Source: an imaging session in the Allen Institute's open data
# In a running mouse, inhibitory neurons of visual cortex grow more active while a picture stands still

Sensory neurons are expected to fire when something changes and to quieten when nothing does. Most inhibitory neurons recorded in the upper layers of this mouse's primary visual cortex did something close to the reverse. When a pattern of stripes turned, they gave at most a brief burst and then sank into a trough lasting several seconds. If the stripes then stayed put, their activity climbed, in the strongest cells for twenty seconds, until the next turn knocked it down again.

The mouse was paid in water for reporting those turns, so the climb looks like anticipation. But the mouse gave up the task a third of the way through the hour, and the climb carried on at full size. What it did seem to need was running, or the arousal that goes with it. The likeliest reading is that running drives these cells, that a fresh picture holds the drive in check, and that the check wears off as the picture ages.

## The cells and the task

Cortical inhibition comes from several families of neurons. Parvalbumin (PV) cells mainly inhibit the cell bodies of excitatory neurons, and somatostatin (SST) cells inhibit their dendrites. VIP cells and SST cells inhibit each other, and layer 1 has further types of its own. Here the calcium indicator jGCaMP8s was expressed in inhibitory neurons of all families, so any family name given to a cell below is a guess.

The recording holds 582 cell bodies in eight planes, from 44 to 320 µm deep, beneath a patch of cortex 400 µm wide. That spans roughly layer 1 to the bottom of layer 2/3. Each plane was imaged 9.5 times a second. Activity is given as ΔF/F, the fractional rise of fluorescence above baseline, and ± marks a standard error across trials.

The mouse, a three-month-old male free to run on a disc, was at the first stage of learning to detect visual change. A static grating filled the screen, with no blank gaps, and turned by 90° every 7 to 38 s (median 9 s), 314 times in all. A lick within a second earned water, and 25 changes brought it free. On 45 sham trials the moment came and nothing turned.

For the first 21 minutes the mouse was on task, though impulsive. It answered 63 of 80 test changes and 2 of 11 shams, and spoiled 210 trials by licking early, which postponed the change. Afterwards it was off task, answering 10 of 209. The same cells therefore met the same stimuli with and without the pursuit of reward.

## 1. A change suppresses most cells, and a long climb follows

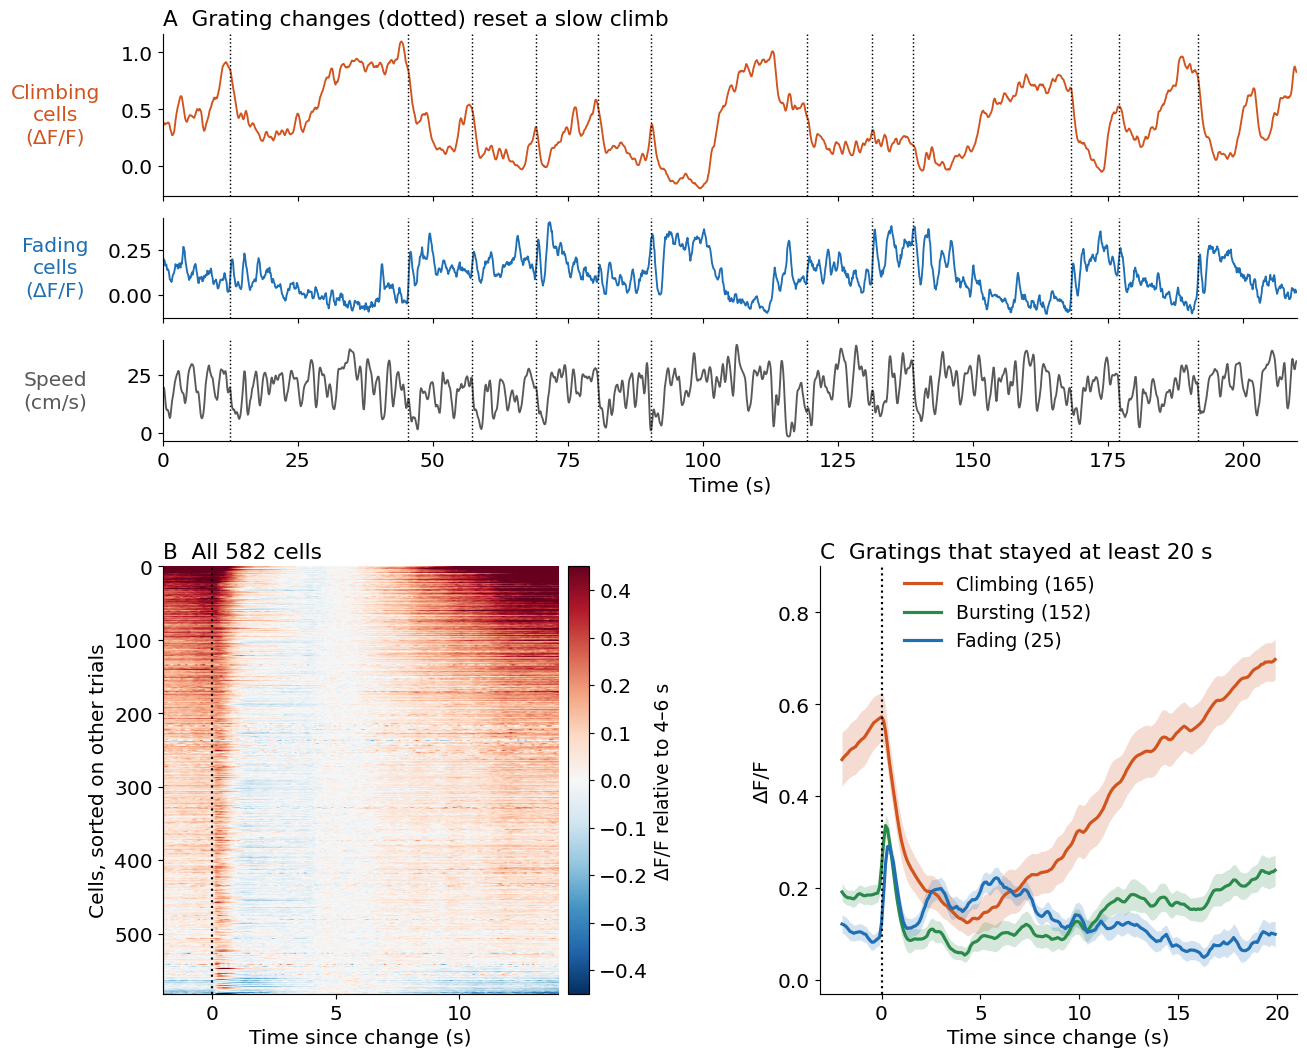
Two to four seconds after a change, 492 cells (85%) were significantly less active than just before it, and only 33 were more active. When the grating then stayed for at least 14 s, 451 cells (77%) rose between about the fifth second and the thirteenth. With light from the surrounding axons and dendrites, the neuropil, subtracted in full, 417 cells still showed the trough and 383 the climb.

In 165 cells, called climbing cells here, the rise exceeded 0.2 ΔF/F. Under the longest-lasting gratings they reached a low of 0.13 at 4.5 s, were halfway up at 12 s and stood at 0.69 by 20 s. The way down was much quicker: after a change they completed half their fall in 0.8 s, including the indicator's decay. They climbed under all four gratings, and in 63 of the 71 long intervals. The size of the climb was a stable trait of each cell, correlating at 0.95 between separate halves of the trials.

In single intervals (panel A) the cells could stay low for ten seconds and then rise within a few. They form a poor clock, and behave more like a population escaping from restraint.

Other work suggests who they are. VIP cells are suppressed by high-contrast gratings (Millman et al., 2020, eLife), and so are cells of the Sncg family (Bugeon et al., 2022, Nature). VIP and PV cells both grow more active during 10 s of a small drifting grating, while most SST cells decline (Heintz et al., 2022, Nature Communications). A slow release from stimulus-driven inhibition is thus a plausible mechanism, although the climb could also be inherited from the unrecorded excitatory cells. Here the climb runs well beyond ten seconds.

## 2. Strong bursts lie deeper, strong climbs shallower

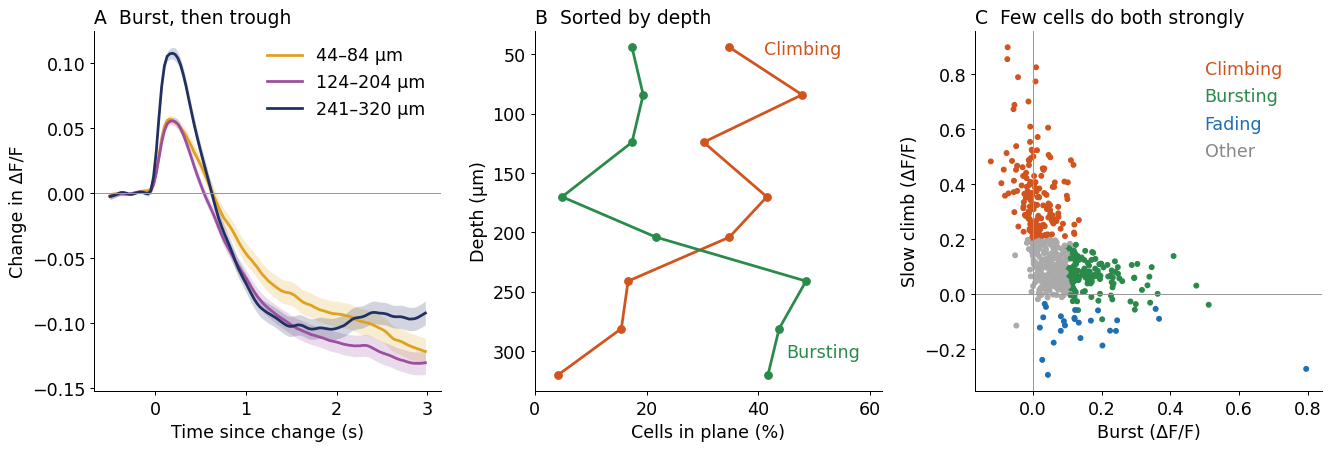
Before the trough, 412 cells (71%) gave a brief burst; 306 did so after full subtraction of neuropil. The population began to rise within one imaging frame, about 0.1 s. In the 152 bursting cells, those with a rise above 0.1 ΔF/F, the response peaked at about 0.2 s, had halved by 0.6 s and was gone by 1.1 s. Another 41 cells skipped the burst and were already falling in the first third of a second.

Strong bursts and strong climbs belonged to different cells. Only 6 cells qualified for both groups, where chance would give 43. Across cells the two measures were opposed (rank correlation −0.58), and they were opposed within each of the eight planes. The groups are the ends of a continuum.

Depth shifted the balance. From 44 to 204 µm, 38% of cells were climbing cells and 16% were bursting cells. From 241 to 320 µm the shares were 12% and 44%. In the deepest plane only 4% of cells climbed strongly, although 77% still climbed detectably. The mean burst was twice as large in the deeper group, even in the first ten minutes.

The burst was no larger after a long wait than after a short one, so any fatigue from the previous change had worn off within about seven seconds. It probably reflects the first wave of visual excitation arriving from the thalamus and layer 4, which PV cells are well placed to receive. If so, the weight of inhibition shifts after every new picture, from a fast, deeper set of cells to a slow, shallower one.

## 3. A small minority fades as the others climb

Twenty-five cells (4%) went significantly the other way. These fading cells responded to the change, dipped, held a second period of activity until about 7 s, and then declined. They were scattered from 44 to 281 µm, and 20 of them preferred one orientation, ten each way. Of 19 cells picked for fading on half the trials, 18 faded on the other half.

The 20 s after the task, when the screen was presumably blank, separated the two groups sharply. Compared with a grating 3–7 s old, at the same mean running speed, the blank took fading cells from 0.33 ΔF/F to zero and climbing cells from 0.70 to 1.42. An old grating thus moved both groups in the same direction as no grating. The blank before the task gave the same signs, more weakly. The likeness has limits, since early in the session the oldest gratings lifted climbing cells above their blank-screen level (0.62 against 0.35).

Fading cells are natural candidates for the restraint on climbing cells. They resemble SST cells, which respond well to large gratings, mostly adapt, and inhibit VIP cells. While the mouse was on task, intervals in which fading cells stayed high were those in which climbing cells stayed low (correlation −0.63 over 45 intervals, allowing for grating and speed).

Several results weaken this idea. The correlation was weak or absent off task, and it turned positive when neuropil was left unsubtracted. Ten of the 25 cells faded only after that subtraction. The other 15 dimmed while the tissue around them brightened, but only five did so significantly. Nor did fading cells clearly lead climbing cells in time. An opposed minority exists, but its size is uncertain and its control over the majority is a guess.

## 4. The cycle outlasts the mouse's interest in reward

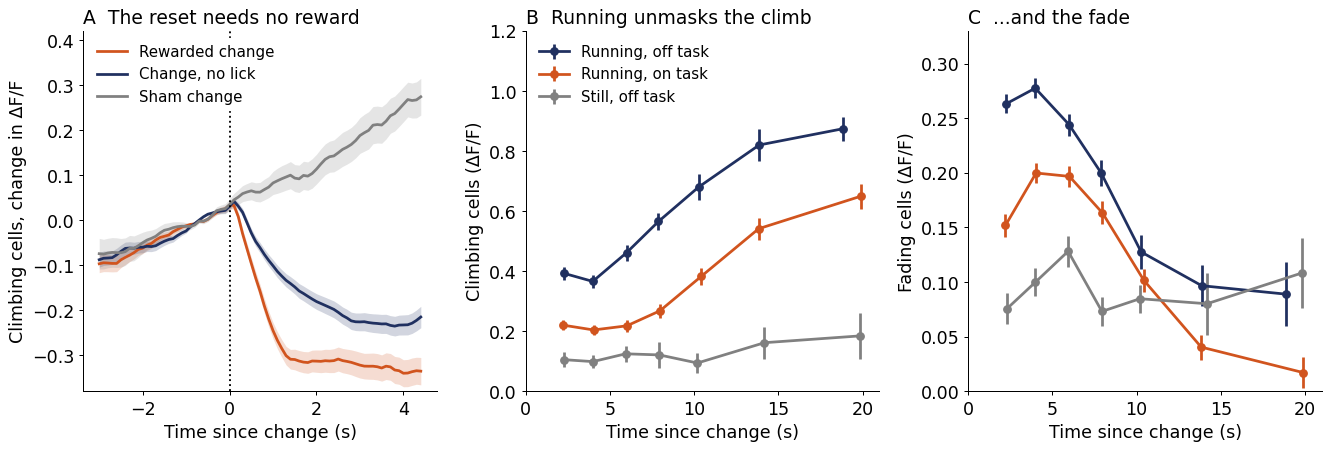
The climb measured 0.36 ± 0.04 ΔF/F while the mouse was on task and 0.35 ± 0.07 after it had quit. It was 0.32 in the 24 long intervals with neither a lick nor a reward. The burst was equally indifferent: 0.17 for rewarded changes in the last ten minutes on task, and 0.17 for ignored changes in the next ten.

The reset needed a real change on the screen (panel A). Climbing cells fell by 0.22 after changes that drew no lick and by 0.32 after rewarded ones. After sham changes, which came at a similar age of the grating, they rose by a further 0.18. The quicker, deeper fall on rewarded trials came with a longer pause in running. With speed and waiting time allowed for, no cell was significantly more active after an earned reward, and 17 were less active. This is a surprise, because reward activates most VIP cells across the cortex in mice learning an auditory task (Szadai et al., 2022, eLife). A small reward response could be hidden here, as water always came during the visual reset.

The mouse had stopped answering, but it had not stopped seeing. When it was running and did not lick, it still cut its speed by at least a quarter after 78% of changes, against 16% of shams. Braking began at about 0.15 s, and mean speed fell from 28 to 12 cm/s by 0.4 s. Most misses during running were therefore not failures of vision.

In well-trained mice, VIP cells ramp up between flashes of familiar images, and ramp further when a flash is omitted (Garrett et al., 2020, eLife). Later work in passive mice found ramps even in naive animals and attributed them to relaxation from the previous stimulus (Huang et al., 2026, Science Advances). This session favours relaxation too, over a much longer interval. It argues against expectation of reward, but cannot exclude expectation of the change itself.

## 5. Running unmasks the climb

Over the whole hour, running was the strongest single influence on these neurons. When the mouse set off from rest, 518 cells (89%) became more active and 7 became less so. In the median cell, running alone accounted for 15% of the variance in held-out activity, against 3% for the age of the grating and 2% for its identity. On task, when the mouse hardly stopped, age mattered more than running (7% against 4%). Broad activation of interneurons by running is well known (Pakan et al., 2016, eLife). Since the mouse braked at changes, the whole cycle might have been a mere echo of its legs.

The timing and the sizes say otherwise. Speed largely recovered in two to three seconds, whereas climbing cells needed more than ten. During sustained running off task, they stood at 0.42 ΔF/F under a grating 3–7 s old and at 0.82 under one older than 11 s, although speed was the same, 24 and 23 cm/s (panel B above). They also climbed, by 0.22, in the 25 long intervals during which the mouse slowed down.

Without running, however, little of the cycle remained. Activity took a few seconds to subside after a stop, and from then on the corresponding levels were 0.10 and 0.16, the latter from only 11 intervals. At 16 changes that fell within long rests, the population gave its usual burst but almost no trough (−0.02 ± 0.02, against −0.11 overall). Fading cells likewise lost their early activity at rest (panel C).

The two influences therefore seem to interact. Starting to run after several seconds of rest raised climbing cells by 0.23 when the grating was less than 5 s old, and by 0.43 when it was more than 8 s old (24 and 9 starts). The probable mechanism is a steady excitatory drive during locomotion, perhaps cholinergic, opposed by visual inhibition that slowly adapts. At rest there is little activity for that inhibition to remove. The drive could be arousal rather than running itself: in one long interval that the mouse spent still but licking, climbing cells rose from about 0.2 to 0.5. Slow changes of arousal, which went unmeasured, could also feed the climb.

## 6. The population keeps a lasting imprint of the stripes

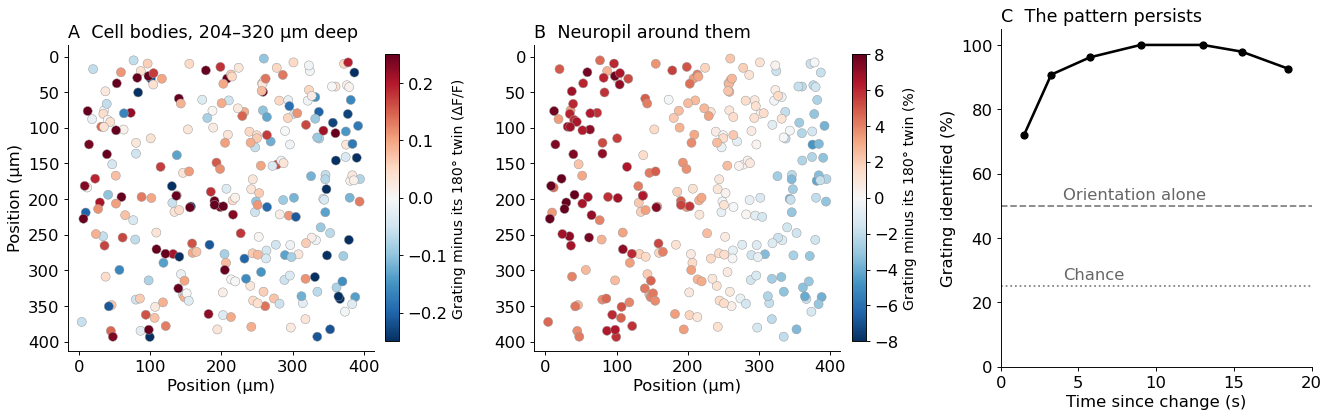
If the climb meant that cortex had stopped registering the picture, the identity of the grating should fade as the climb proceeds. It did not. The pattern across cells at 5–6.5 s identified which of four gratings was showing on 96% of held-out trials, where chance is 25%. The same pattern identified 71 of 71 gratings at 12–14 s and 25 of 27 at 17–20 s (panel C).

Part of this signal was orientation. Several seconds after a change, with running allowed for, 294 cells were more active under horizontal stripes and 77 under vertical ones. The two strictly alternated, so after-effects could contribute. The four gratings were two pairs of twins, each a pattern and its 180° rotation, which should differ only in where the light and dark bars fall. Yet 422 cells (73%) distinguished the twins of at least one pair, and 418 did so after full subtraction of neuropil. In the median cell, the horizontal twins differed about as much as horizontal differed from vertical (0.07 and 0.05 ΔF/F). Sensitivity to those twins grew with depth, from 45% of cells in the top two planes to 70% in the bottom two.

This preference was laid out across the cortex (panels A and B). In the third of the field at one side, selective cells favoured one horizontal twin by 84 to 32. In the opposite third they favoured the other by 72 to 27. The trend ran the same way in all eight planes, most steeply in the deep ones pictured. Over all planes, position explained 55% of the variation in the neuropil but only 11% among cell bodies, so neighbouring cells often disagreed. The vertical pair gave a much weaker gradient.

Visual cortex holds a map of the visual field, and the simplest explanation is that this patch straddled the image of an edge between two broad bars. Interneurons that pool nearby inputs would inherit the local pattern of light and dark. Receptive fields were not mapped, so this remains an inference. Small eye movements, especially during running, may keep the imprint fresh.

## 7. Activity is dense, and the deeper cells brighten over the hour

These neurons were far from sparse. The median cell was clearly active, above both its noise and 0.2 ΔF/F, for 35% of the hour (22% in the first quarter, 48% in the last). Only 10 cells had traces dominated by rare large events (skewness above 2), and one shared fluctuation carried 38% of the population's variance. On task, climbing cells were active half the time, and half of that time lay in episodes longer than 11 s. Bursting cells were active 15% of the time, and their corresponding episode length was 2 s. The long plateaus probably reflect sustained firing.

Between the first and last quarter hours, the median cell's fluorescence during running, net of neuropil, rose 1.9-fold at 204–320 µm and 1.3-fold at 44–170 µm. A smaller rise occurred at rest, and the focal planes had moved by no more than 3 µm. Meanwhile the mouse changed from steady running to faster sprints separated by full stops. A change of state is plausible, though the rise persisted at matched speeds.

The brightening should not be taken as a laminar change in firing. It grew steadily from 1.1-fold at 44 µm to 1.4-fold at 170 µm, then jumped to 1.8-fold at 204 µm, just where the microscope appears to switch between its two beams. The neuropil brightened too. Optics, or an effect of prolonged illumination, could contribute. A drift this slow cannot produce the cycle, which restarted with each change of grating.

## What this suggests about the circuit

In this one mouse, the inhibitory population carried three things at once: that the picture had just changed, which picture it was, and, during running, roughly how long it had been there. None of them required the pursuit of reward.

The consequence for excitatory neurons, which were not recorded, depends on who the climbing cells are. If they are mostly VIP cells, the climb would progressively free excitatory dendrites from SST inhibition while a moving animal sees nothing new. If many are layer 1 cells that inhibit those dendrites directly, it would do the reverse. In either case, the inhibitory network that meets a new image after twenty seconds of sameness is in a very different state from the one that meets it after seven.

